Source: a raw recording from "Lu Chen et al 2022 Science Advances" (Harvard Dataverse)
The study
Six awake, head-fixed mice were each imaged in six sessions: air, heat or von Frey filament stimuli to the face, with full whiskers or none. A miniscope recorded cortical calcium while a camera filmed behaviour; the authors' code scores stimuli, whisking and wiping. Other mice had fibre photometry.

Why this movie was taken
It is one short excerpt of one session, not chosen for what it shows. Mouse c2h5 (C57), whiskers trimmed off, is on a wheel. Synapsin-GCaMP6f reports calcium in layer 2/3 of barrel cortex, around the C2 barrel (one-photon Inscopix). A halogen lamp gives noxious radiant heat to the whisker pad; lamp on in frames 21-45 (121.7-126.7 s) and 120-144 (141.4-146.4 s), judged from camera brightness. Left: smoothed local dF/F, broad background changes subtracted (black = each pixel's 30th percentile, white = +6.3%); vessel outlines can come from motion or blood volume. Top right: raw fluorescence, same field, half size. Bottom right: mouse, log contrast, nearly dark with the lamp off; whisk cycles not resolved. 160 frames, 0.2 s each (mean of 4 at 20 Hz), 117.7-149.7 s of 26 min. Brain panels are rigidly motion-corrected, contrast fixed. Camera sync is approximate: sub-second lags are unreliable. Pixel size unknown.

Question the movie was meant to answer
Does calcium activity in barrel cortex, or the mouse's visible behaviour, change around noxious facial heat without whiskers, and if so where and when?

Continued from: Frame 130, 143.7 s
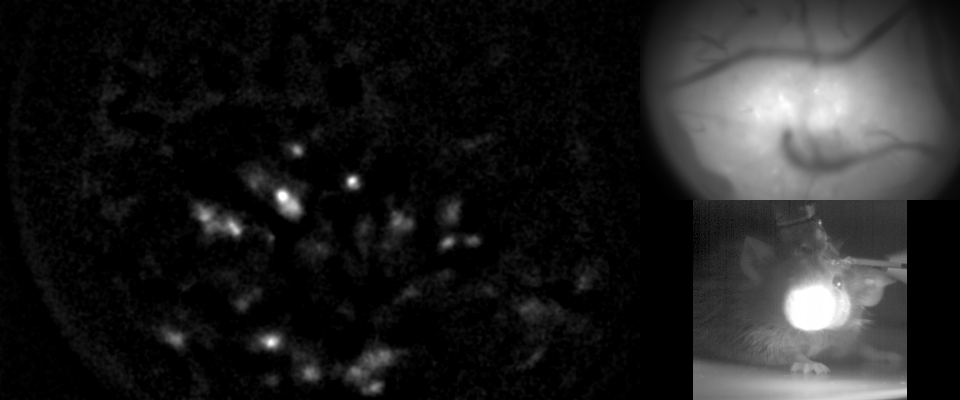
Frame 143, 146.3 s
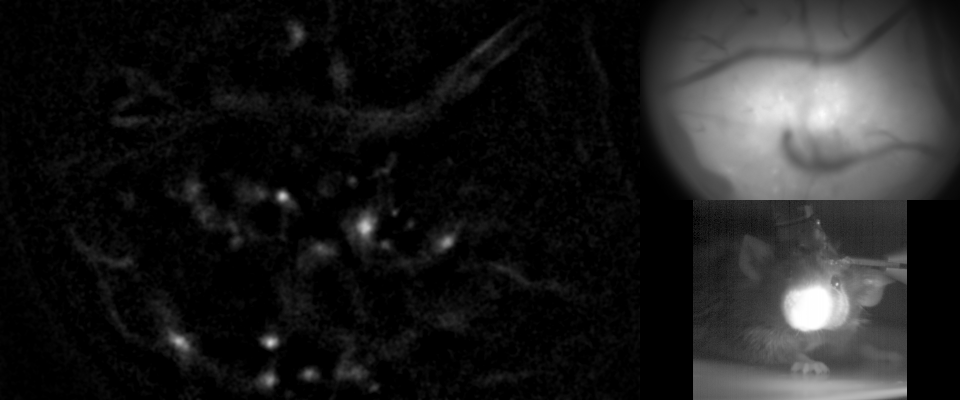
Layer 2/3 sustains its fourth shared event for about a second, then lets it thin into staggered firing while the heat continues. The brightest central cell strengthens by 144.1 s and stays strong through 144.5 s, as two lower-edge cells also become bright. All three then decline slowly, more slowly than GCaMP6f decay alone would explain, so they probably keep spiking at falling rates. Meanwhile a cell between the centre and one flank builds from 144.5 s to become one of the strongest by 146.3 s. Late flares on that flank, where the event's first pair lay, and near the opposite lower edge suggest repeated firing at sites active earlier.

As in the first exposure, activity outlasts the initial rise. The mouse keeps its forepaw planted and does not wipe, so obvious stepping cannot readily explain this late phase; heat drive, arousal or unresolved whisking remain possible. Only at 146.3 s, as the lamp starts to dim, do the ear and flank begin to stir.

The upper vessel brightens from 144.5 s, the opposite of the darkening during the second event. This weakens the idea of a consistent event-linked dilation; blood volume, motion or fading neuropil could contribute.

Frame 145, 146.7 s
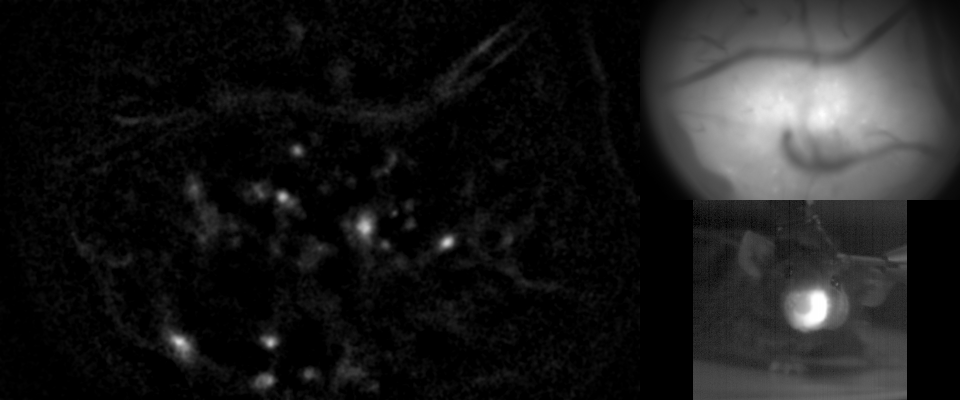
Layer 2/3 carries the late phase of its fourth shared event through lamp-off, with no abrupt drop and, so far, no group response to offset. The main cells at the centre, on one flank and near the lower edge keep much of their signal, which GCaMP6f decay with some continued firing could explain over 0.4 s. The top-edge cell fades, while a compact cell above the central cluster becomes distinct by 146.7 s. This is turnover of single cells, much as at the end of the first exposure.

The mouse, however, now moves its whole visible body. Its forepaw shifts back along the wheel by about half a paw width as the lamp dims, with the digits still low, while the ear and flank lift. This probably means a small step or postural adjustment, or the wheel rolling beneath a planted paw. It could reflect relief or discomfort, or be spontaneous, and the first lamp-off brought no such movement. Residual glow and warm skin prevent a clean link to heat ending. No paw reaches the face, so this exposure too ends without visible wiping.

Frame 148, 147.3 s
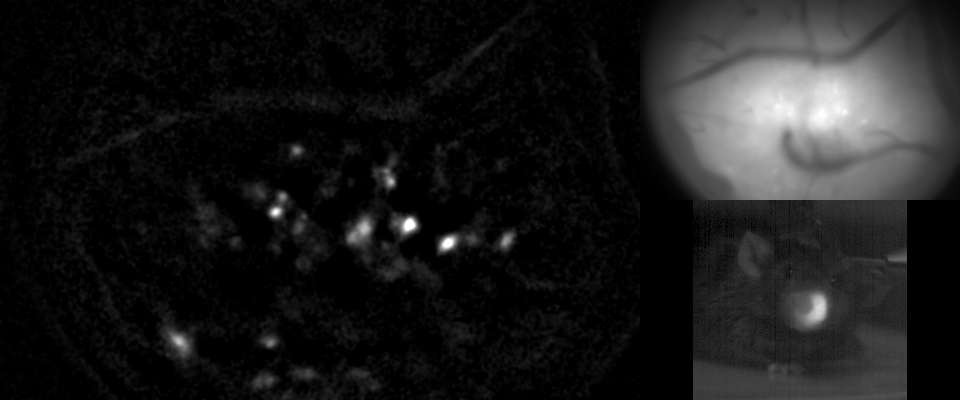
Layer 2/3 regains shared activity as the lamp fades, recruiting separate cells while others from the fourth event decline. By 146.9 s a new cell appears between the centre and the far flank, along with another farther out on that flank. Both strengthen by 147.1 s with the already active flank cell between them, and the inner cell keeps rising to 147.3 s. A cell below the fading member of the opposite mid-field cluster also flares, and a group above the centre joins last. Sharper spots in raw fluorescence support real calcium entry, while the lower-edge cells dim as firing slows.

A group response thus follows this offset, whereas the first offset recruited only two isolated cells, so this is not a repeatable off-response. The recruitment follows the forepaw shift, which slows after 146.9 s, so movement, whisking or arousal could drive it, as could still-warm skin. The first offset, without movement, had no such event, which favours a link to movement or arousal over heat ending. The digits remain by the wheel, with no wiping.

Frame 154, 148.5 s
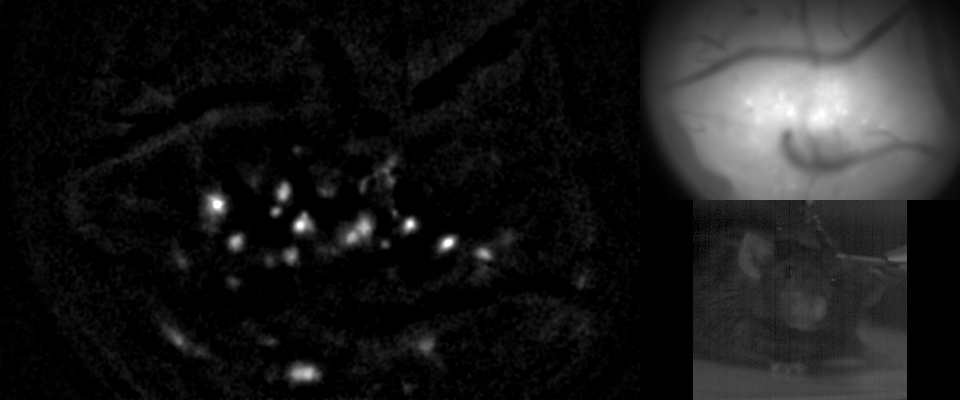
Layer 2/3 builds the recruitment after lamp-off into a fifth shared event, and the balance of activity shifts from one flank toward the opposite one. A cell in the opposite mid-field cluster rises from 147.5 s and peaks near 148.1 s, while a lower-edge cell brightens alongside it. From 147.9 s several more cells on that side join, and the outermost keeps strengthening to 148.5 s. New spots in raw fluorescence support real calcium entry. Meanwhile the farthest cell of the first-active flank fades and its brighter neighbours dim slowly, though another cell there flares at 148.5 s. Shared drive with differing cell thresholds fits this staggered order, but some local spread between neighbours is possible.

The first lamp-off was followed by decline, so ending heat does not reliably evoke this event. The paw stays low with at most a slight shift, and no wiping is visible; arousal, whisking or lingering skin heat remain candidates. Paired dark and bright vessel edges by 148.5 s suggest brain motion, which would fit a body movement that the dim camera barely shows.

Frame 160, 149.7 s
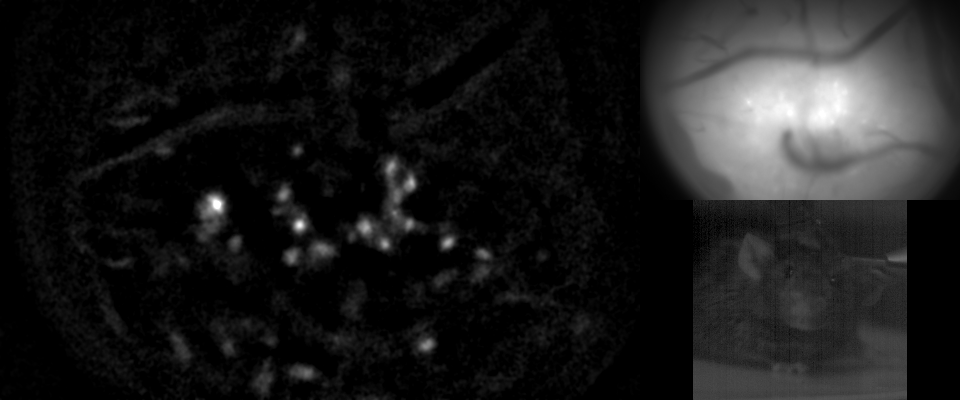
Layer 2/3 prolongs its fifth shared event by passing firing among cells, rather than returning to quiet. The outermost cell on the later-active flank stays bright, probably still spiking, while diffuse signal grows beside it from 148.9 s, perhaps from a neighbour or neuropil. The opposite flank and main lower-edge cell fade. In the mid-field, one cell dims until 149.1 s, then flares again by 149.5 s as a broader spot below it builds. The group above the centre, weak since its earlier turn, re-brightens at 149.5-149.7 s, so local renewed input is likely.

Three seconds after the first lamp-off, cortex was sparse, so this persistence is not a consistent aftermath of heat. The lamp's afterglow dies away with the digits still by the wheel and no wiping seen. Shared events followed both lamp onsets by 1-1.5 s, but others began with the lamp off. All four events from 122.7 s onward came with or within about 0.6 s after a movement of the paw or body; only the first did not. This excerpt therefore suggests a possible heat-related increase, without separating heat from arousal, movement or spontaneous activity.

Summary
Heat-sensitive trigeminal endings in facial skin signal through brainstem and thalamus to barrel cortex, which is also influenced by arousal and movement. GCaMP6f reports the resulting layer 2/3 firing. Activity was sparse at 117.7 s, and scattered cells fired together from about 120.7 s, just before the lamp and with no visible movement. In the first exposure, the mouse lifted an ear and drew a forepaw back from 122.1-122.3 s; a larger event began at 122.7 s, peaked near 123.9-124.5 s and persisted with changing members to 126.2 s. It waned around lamp-off without movement, leaving cortex quietest by 136.2 s. A third event arose with the lamp off: a few cells fired at 139.0-139.2 s, as the paw stepped, and more at 139.8-140.8 s. In the second exposure, a slight paw shift at 142.3 s preceded a fourth event that grew from 142.9 s and thinned by 146.3 s. A fifth followed a paw, ear and flank movement around lamp-off, growing from 146.9 s and continuing to 149.7 s. Cells joined in staggered order, suggesting shared drive with cell-specific responses. The mouse never visibly wiped its face.

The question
The movie answers this partly. Activity does change around heat: scattered cells in the centre, on both flanks and near the lower edge joined 1-1.5 s after both lamp onsets (122.7-123.9 s and 142.9-143.7 s) and stayed active for seconds. The active area peaked about 3.5 and 2 times higher than in the lamp-off third event, but the fifth event, after the lamp went out, was as large as the fourth. Heat specificity is not shown, because events also began before the first onset and with the lamp off, and movement preceded both exposure events. Comparable excerpts from three other whisker-trimmed mice also show rises, reaching half-height 1.6-3.4 s after lamp onset. In one (c2h4) the first rise came with no obvious movement, so gross movement is not essential, but that mouse had equally large lamp-off events. In other work, few layer 2/3 neurons in the barrel field responded to noxious whisker-pad heat (PMC9243138). Offset gave no consistent response. Behaviour did change: the mouse moved 0.6-0.8 s after each lamp onset, clearly the first time and slightly the second, and moved again at the second offset. Whisking was unresolved, and two exposures are too few.

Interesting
1. Membership changes between events, with little sign of a heat-specific set. Some sites recur, such as a lower-edge cell bright at both 126.2 and 143.7 s. Yet of 71 detected sites only 8 rose in both exposure events, about the 7 expected by chance, while 12 were shared between the second and fifth events. Low confidence, since sites may merge cells; extract cells and test their reliability across all heat, air and no-stimulus periods against shuffled times.

2. Shared events may follow body state. All four visible movement bouts (122.1-124.7, 139.2, 142.3 and 146.3-147.5 s) came with or within about 0.6 s before a shared event, while the quietest cortex at 136.2 s accompanied stillness. In other mice about a third of layer 2/3 neurons become more active at running onset (PMC6565743). Movement, arousal or whisking could therefore set excitability, or heat could drive both movement and cortex. Moderate confidence in the association, low in its cause, and the first event had no visible movement; add infrared video, pupil and wheel tracking, and compare matched movements with and without heat.

3. After its first movement, the mouse stayed nearly still through most of each five-second exposure (124.7-126.2 s, 142.5-146.1 s) without wiping. It could be bracing, or the heat may have been tolerated. The absence of visible wiping is fairly sure, its meaning unsure; measure skin temperature, facial muscle activity and wiping at graded heat.

